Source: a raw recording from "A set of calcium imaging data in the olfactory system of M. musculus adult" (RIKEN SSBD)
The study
Two-photon GCaMP calcium imaging of the olfactory system in living adult mice (sensory neuron cell bodies, their axon terminals in glomeruli, and mitral/tufted cells), comparing activity during nasal airflow and during odors at several dilutions.

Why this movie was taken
It is one trial of a concentration series that also has a blank and guaiacol-mixture trials. The mouse is tracheotomized, with artificial sniffing (one cycle per 0.6 s, inferred). GCaMP3 reports calcium in mitral/tufted cells of the olfactory bulb (dendrites in glomeruli, inferred). Odor: a mixture containing acetophenone, 1:100 (inferred from the file label; proportions unknown). Stimulus times are not recorded; onset is put at about 55 s by inference, and the offset is unknown. Both panels show the same 509 x 24 µm strip, 0.66 µm per pixel. Top: fluorescence in gray, fixed contrast, lightly smoothed. Bottom: dF/F against the mean of 48-53 s, 4 µm blur: black no change, red +30%, yellow +80%, white +150% or more, blue -25%, cyan -50%. 207 frames, 0.106 s apart, each the mean of 3 scans, cover 48.0-69.8 s of a 73 s recording. Motion and bleaching are not corrected.

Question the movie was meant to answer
Does fluorescence along the strip change during the trial, and if so where, when and in which direction?

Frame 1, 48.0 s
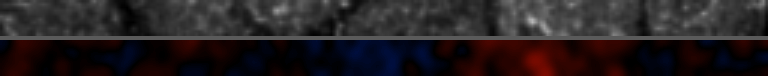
The strip probably crosses several glomeruli of the olfactory bulb, where mitral and tufted cells spread their apical dendrites into tufts. In the mouse, the sensory neurons feeding one glomerulus generally express the same odorant receptor, so each glomerulus is a separate input channel. Their axons release glutamate onto the tufts, while periglomerular and other interneurons inhibit both the axon terminals and the tufts. Calcium entering the dendrites during synaptic drive and spiking brightens GCaMP3, so the reporter follows bulb output after this local processing. Artificial sniffing sets the airflow, which can itself drive sensory neurons, and the acetophenone mixture will test which channels it excites and which it suppresses.

At 48.0 s, well before the inferred odor onset, the tissue is at rest under airflow alone. Finely mottled neuropil forms stretches roughly 50 to 100 µm long, parted by narrow dark gaps that are probably glomerular borders or blood vessels. Bright processes mark two of them, one on each side of a more even middle stretch. Calcium is close to its baseline mean: the bright stretch nearer the outermost end averages about 6% above it, up to roughly 15% at one spot, and the middle stretch sits slightly below. That unevenness could be spontaneous or sniff-driven activity, but slight tissue movement or noise could also produce it, and one frame cannot separate them.

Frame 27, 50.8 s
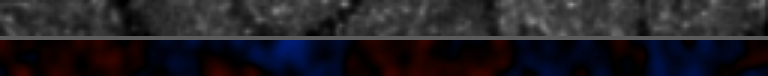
The glomerular tufts are at rest but already paced by the artificial sniff: calcium in almost every stretch rises and falls about once per 0.6 s, by some 4 to 15% from trough to peak, with no sustained response. The bright stretch beyond the middle one, elevated at 48.0 s, peaks at 48.5, 49.1 and 49.7 s at roughly 7 to 11% and dips in between, so its early elevation belonged to a repeating cycle whose peaks are lower by 50.3 s.

The swings fill whole stretches, stop near their dark borders and differ in phase. The bright-process stretch on the inner side of the middle one peaks at 48.7, 49.4, 49.9 and 50.5 s, close to when the middle stretch and the far end are lowest; the stretch between it and the far end barely swings. That favors separate glomerular channels over random noise. Airflow-driven input reaching each glomerulus at its own phase of the sniff could produce it. In other mouse work, imaged baseline sniff locking was clearest in tufted cells and weaker in mitral cells (PMC7378796), so tufted dendrites may carry much of this rhythm. The tissue shifts sideways by less than about 0.1 µm with no clear sniff rhythm, so lateral movement is not the cause; small shifts in depth remain possible.

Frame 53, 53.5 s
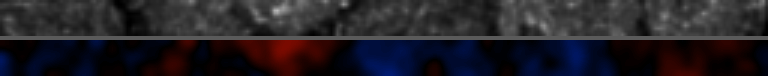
The tufts remain in resting, sniff-paced activity with no odor response yet: averaged over a stretch, calcium stays within about 10% of its mean. What stands out is a steady opposition. The bright-process stretch on the inner side of the middle one peaks at 51.2, 51.7, 52.3, 52.9 and 53.5 s, once per sniff, and the middle stretch, with the far end, is low at those times and high between them. The two are about half a cycle apart throughout; moments when they look flat are only where their swings cross the mean. The stretch beyond the middle runs slightly ahead of the middle one and sinks a little, so its peak at 52.8 s barely reaches baseline.

Airflow-driven sensory input arriving at different sniff phases could produce this, as each glomerulus would peak at its own time; inhibition between glomeruli might sharpen the contrast. The fine processes look crisper when their stretch brightens, which more calcium in those dendrites would itself produce. Sniff-linked movement in depth remains an alternative, though sideways shifts are far too small. Any odor response must outlast or exceed these swings.

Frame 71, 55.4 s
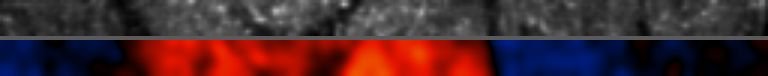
Several neighboring channels have probably just received their first odor-driven input: calcium jumps between 55.3 and 55.4 s by about 30% in the middle stretch, 25% in the quiet stretch beside the far end, and 20% in the bright-process stretch lying between them. The rise nearly fills all three, weakens at the gap before the middle one and stops sharply at the outer borders, as expected if sensory axons excite whole tufts of selected glomeruli. Its timing fits the inferred odor onset.

Until 55.1 s the tufts only repeated their resting cycle. The middle stretch was low whenever the bright-process stretch was high, and the quiet one swung by only 3 to 4%; now all three rise together, well beyond those swings, which makes movement alone an unlikely cause.

The stretch beyond the middle one and the far end sit about 8% and 4% below baseline, but they dipped similarly at this phase before, so inhibition is not yet shown. Whether the rise lasts beyond one sniff is still open.

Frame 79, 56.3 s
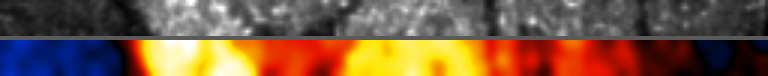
The odor response outlasts one sniff and is recruiting another channel. Calcium in the middle channel and in the channel beside the far end averages roughly 125 to 140% above baseline by 55.7 to 55.8 s, with cores near 150%. The one beside the far end then sags and rebrightens by 56.3 s, about one sniff after its first peak, as expected if each sniff renews sensory drive before GCaMP3 signal has decayed. The middle channel peaks slightly later and declines without rebounding.

The bright-process part, separated from this strong channel by an oblique border, responds less and more briefly with each sniff: it peaks near 40 to 50% at 55.6 and 56.0 s and falls to about 23% in between. It is probably a different glomerulus, or a different mix of tuft and other neuropil.

The stretch beyond the middle sinks to about 10 to 13% below baseline until 56.0 s, missing the resting peak due near 55.7 s, then averages about 30% above it by 56.3 s, up to roughly 50%. Its first odor effect is therefore a brief suppression, and a weaker receptor match needing a second sniff may add to the delay. The far end also loses its sniff pulses, sinking smoothly to about 10% low. Because a neighbor pulses strongly at the same moments, real suppression is likelier than tissue movement. It could come from inhibition or from reduced sensory drive.

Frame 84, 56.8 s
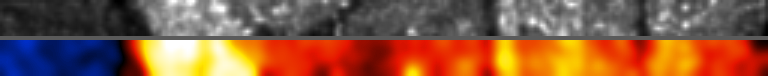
Activity is shifting between output channels. The middle channel gets no visible renewal from this sniff: its calcium falls steadily from roughly 90% to 30% above baseline, with a time constant near 0.5 s, slowly enough to reflect GCaMP3 signal decaying after the tufts lose drive. One small spot there stays near 80%, perhaps a dendrite that is still active. Feedback inhibition of the sensory terminals, inhibition from neighboring glomeruli or a failure of the strongly driven sensory neurons themselves could end this response early. The strongest channel stays near or above 150% at its core, sagging only slightly around 56.6 s, so its excitation is sustained.

The stretch beyond the middle peaks at 56.4 s, dims until 56.6 s, then jumps higher, to roughly 50-80% by 56.8 s. The outermost stretch beside it, near baseline until 56.6 s, joins abruptly at about 30-60%, one sniff after its neighbor. Weaker inputs that build over successive sniffs could explain this stepwise recruitment. Their fine processes sharpen as they brighten, as active dendrites would; depth movement is an unlikely cause, since the far end shows no matching pulse.

The far end stays about 10% low and almost flat through this sniff, favoring suppression over a resting dip.

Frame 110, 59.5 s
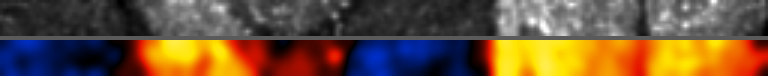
The bulb's output has swapped channels: the middle glomerulus, excited among the first, is now suppressed, while the two late channels dominate. The middle channel's calcium falls below baseline first on the side nearest the bright processes, by 57.3 s, then across most of the stretch, reaching about 10% low on average through 59.5 s. Its resting sniff pulses are gone too, as in the far end, falling from about 7-10% to under 1%. GCaMP3 decay alone would stop at baseline, so resting airflow-driven activity has been removed as well. Periglomerular or other interneurons could do this, but so could loss of the glutamate input itself: in other mouse work, suppressed mitral/tufted calcium nearly always came with suppressed glutamate signal (PMC8059884). The lingering spot fades by 58.8 s, perhaps a slower-clearing cell body or dendrite.

The two late channels climb in a staircase, one step per sniff, until peaks reach about 100% by 58.1 to 58.6 s; each then falls to about 60-70% between sniffs, consistent with input building over sniffs or release from inhibition. The strongest early channel drifts down to roughly 65%, suggesting adaptation. The bright-process part pulses every sniff between about 10 and 40%, peaking some 0.2 s before the late channels, whereas at rest it peaked about 0.2 s after the one next to the middle. Thus odor changes sniff timing as well as strength. Strong pulsing beside pulse-free stretches argues against tissue-wide movement, in depth or sideways.

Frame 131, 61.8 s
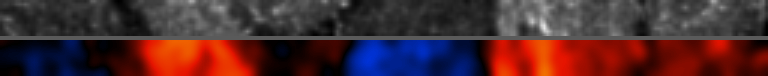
The two late channels lose their excitation abruptly, probably because odor-driven input is ending. Until 61.1 s their calcium rises and falls together once per 0.6 s sniff, between about 55-65% and 90-105% above baseline, as expected if sniffs keep renewing the drive. No renewal follows the 61.1 s peak: it falls to about 25% in the channel beside the middle one, with a few processes near 45%, and to about 13% in the outermost by 61.8 s, with a decay of about half a second. Both keep their borders and recognizable processes as they dim, so lost synaptic drive followed by GCaMP3 decay fits better than drift. Odor offset is the simplest cause, but adaptation, inhibition or a weak sniff could also do it.

The strongest early channel shows no matching collapse, easing from about 65% to 35% with a small ripple at each sniff, so its sensory input or tuft activity probably outlasts theirs. The bright-process part pulses every sniff to just over 30% until 60.9 s, then gives a weaker pulse of about 23% at 61.4 s and returns to near baseline.

The middle channel stays about 10-13% low and without sniff pulses even as the late channels fade, so its suppression does not simply track their activity; inhibition or lost input may linger. The far end begins to recover toward baseline.

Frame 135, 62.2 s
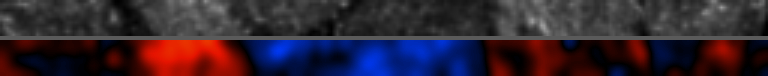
The odor response is now draining from the late channels, while the strongest early channel still gets brief renewed drive. Calcium in the two late channels keeps falling, from about 25% and 13% at 61.8 s to within about 5% of baseline on average by 62.2 s. A few small spots stay higher, perhaps slower-clearing processes. With no rebound by 62.2 s, this fits GCaMP3 decay after input stops, though inhibition could hasten it.

The strongest channel instead rises from about 35% to 47% at 61.9 s, then falls to roughly 25%. That may be a sniff carrying residual odor to its more sensitive receptors.

The bright-process part sinks from baseline to about 10% below, beyond its resting troughs, and misses the sniff peak due near 62.0 s, joining the still-low, pulse-free middle channel. This is probably a brief suppression as the odor ends, through inhibition or fatigue of its sensory drive, rather than one more resting swing. The far end does the reverse: it dips until 62.0 s, then comes back to baseline at 62.2 s, as if its own sniff pulse were returning.

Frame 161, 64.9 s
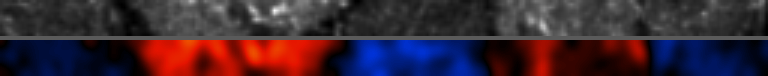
Most odor-driven excitation has drained away, and sniff-paced pulsing returns channel by channel. The bright-process part first sinks further, to about 14% low at 62.3 s, and stays below baseline between small pulses until 62.9 s, so its suppression after the main response lasts about a second. Its sniff peaks then grow from about 1% at 62.5 s to 9%, 17% and 24-25% by 64.3 to 64.9 s. The strongest early channel decays to roughly 10-20% above baseline by 63.3 s and then pulses with it, peaking near 20 to 27% at each sniff. Recovery of sensory drive, release from inhibition or residual odor could strengthen these pulses beyond their resting size; a depth change in this part cannot be excluded.

The late channel next to the middle one pulses around a level near baseline, with two small spots staying higher. The outermost one slips about 7-10% below and its pulses nearly vanish, so it too is now probably suppressed after its response. The middle channel stays about 15% low without pulses, so its suppression outlasts the main excitation. Bleaching is an unlikely cause, since the far end has returned to its baseline level and its normal sniff swings.

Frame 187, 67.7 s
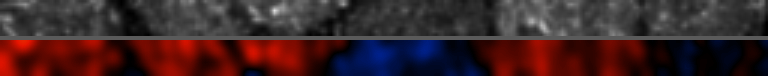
Suppression is beginning to lift in the middle channel as sniff-driven activity returns to it. The middle tufts stay about 11-15% low and almost pulse-free until 66.5 s. They then resume pulsing with each sniff, rising to about 4% low at 66.7 s, dipping to 10% low at 67.0 s, nearly reaching baseline at 67.3-67.4 s and slipping partly back by 67.7 s. Pulses and level recover together, as expected if the same airflow-driven input is being restored, whether by waning inhibition or by recovering sensory neurons.

The strongest early channel and the bright-process part pulse together at every sniff, the first between about 8 and 26%, the second from about 10% in the troughs to peaks of 30-34%, clearly above its resting swings. The far end keeps opposing them, low at 66.7 s, but its whole cycle steps upward at about 67 s, to peaks of roughly 15-17%.

The outermost channel loses its deficit and the late channel beside it gains slightly in the same second. So several channels change almost together, which shared airflow input could cause. Small depth shifts could contribute too, but the middle channel's return of pulses is more than a change in brightness.

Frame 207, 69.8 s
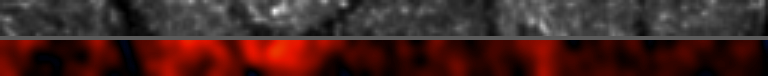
The bulb's output is pulsing at the sniff rate, and the middle channel is largely freed from suppression. Its pulses climb around a rising level, with troughs near 5-7% low and peaks of about 3% at 67.9 s, 8% at 68.5 s and 9% at 69.1 s, ending slightly high, so sniff-driven input now offsets any remaining suppression.

The strongest early channel and the bright-process part peak together at each sniff, at 67.9, 68.4, 69.1 and 69.6-69.7 s, the second at about 32-35%, and fall to about 10% between. The far end opposes them, peaking at 68.2, 68.7 and 69.4 s at up to about 19%.

The middle channel now rises with the bright-process part and against the far end, the reverse of before odor, when it ran with the far end. The far end and the bright-process part have kept their opposition, so the middle channel has moved by about half a sniff cycle relative to both. Lasting changes in its sensory drive or inhibition could shift its phase. Movement explains this less easily: sideways drift totals only about 0.3 µm, though a changed depth of focus is not excluded and might help hold the bright-process part above baseline. The late channels show no renewed odor-sized response.

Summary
In the mouse bulb, sensory axons excite mitral/tufted tufts within each glomerulus, while interneurons restrain axons and tufts. GCaMP3 calcium therefore reports bulb output after local processing. From 48 to 55.1 s, almost every stretch pulsed once per 0.6 s sniff, within about 10% of baseline and at its own phase, as airflow-driven input would produce. At 55.4 s the middle channel, the strong channel beside the far end and the bright-process part switched on together, the first two averaging 125–140% by 55.7–55.8 s. The far end was suppressed at once and lost its pulses. The middle channel then decayed, fell below baseline from about 57.3 s and lost its pulses too, while the strong one stayed excited. Two later channels joined at about 56.1 and 56.7 s, climbed one step per sniff, pulsed between about 55 and 105%, then collapsed after 61.1 s, probably as odor input ended. Middle-channel pulses and level recovered from about 66.7 s.

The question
Yes, fluorescence changes along the strip, in both directions and within sharp tissue borders. At 55.4 s the strong early channel, the bright-process part and the middle channel rise. Far-end suppression, about 10% deep, lasts until about 62 s, and the stretch beyond the middle dips about 12% before its own rise. By 59.5 s the middle is about 10% low, both late channels pulse around 80% and the strongest early channel is about 65% high. At 62.2 s the late channels are near baseline, the middle remains low and the bright-process part is briefly suppressed. By 69.8 s most tissue is near or modestly above baseline.

The movie answers where, when and in which direction clearly for the rises and well for the main dips, because suppressed stretches lose their sniff pulses while neighbors keep theirs, which tissue-wide movement would not do. Depth drift was not measured. In the blank trial of the series the sniff rhythm persists throughout, the far end is not suppressed and the middle channel shows no lasting dip. Only small rises appear, up to about 30% in the middle channel near 55.5–57 s and again near 62 s, and up to about 25% in the strong early one. These suggest stimulus switching or residual odor, and agree with onset near 55.4 s and an end near 61–62 s. Attribution of the large changes to odor is therefore good, though stimulus times are not recorded and this is one trial of each. The far end's late rise after 67 s is less secure, because a smaller rise occurs in the blank.

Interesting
1. The middle channel is excited among the first, then suppressed and pulse-free for about 9 s, some 5 s beyond the end of the main excitation. This could reflect inhibition of terminals or tufts, or failure of the sensory input itself; elsewhere, suppressed mitral/tufted calcium nearly always came with reduced glutamate signal (PMC8059884). The same sequence appears in guaiacol-mixture trials of this strip at 1:100 and 1:900, so I am confident of it, but not of the mechanism. Imaging sensory terminals in the same glomeruli, with GABA receptor blockers applied locally, would separate these sites.

2. The late channels join about one and two sniffs after the early ones, reach full size by about 58 s, yet end together within about a second. Weaker receptor affinity, slow odor build-up or release from early inhibition could delay them. In the guaiacol trials, the late channel beside the middle one started about 0.5 s later relative to the early ones at 1:900 than at 1:100, and the outermost one did not rise until about 62 s at 1:900. That fits a delay that lengthens at lower dose. Varying concentration, with odor arrival and sniff phase recorded, would test this.

3. Neighboring stretches pulse at different sniff phases, and after odor the middle channel has moved by about half a cycle relative to both the far end and the bright-process part, which keep their own relation. No such change occurs in the blank. This could mean altered sniff-phase coding; my confidence is moderate that the shift is real and low about its cause. A calcium-insensitive red marker, repeated trials and altered sniff rate would distinguish activity from depth movement.

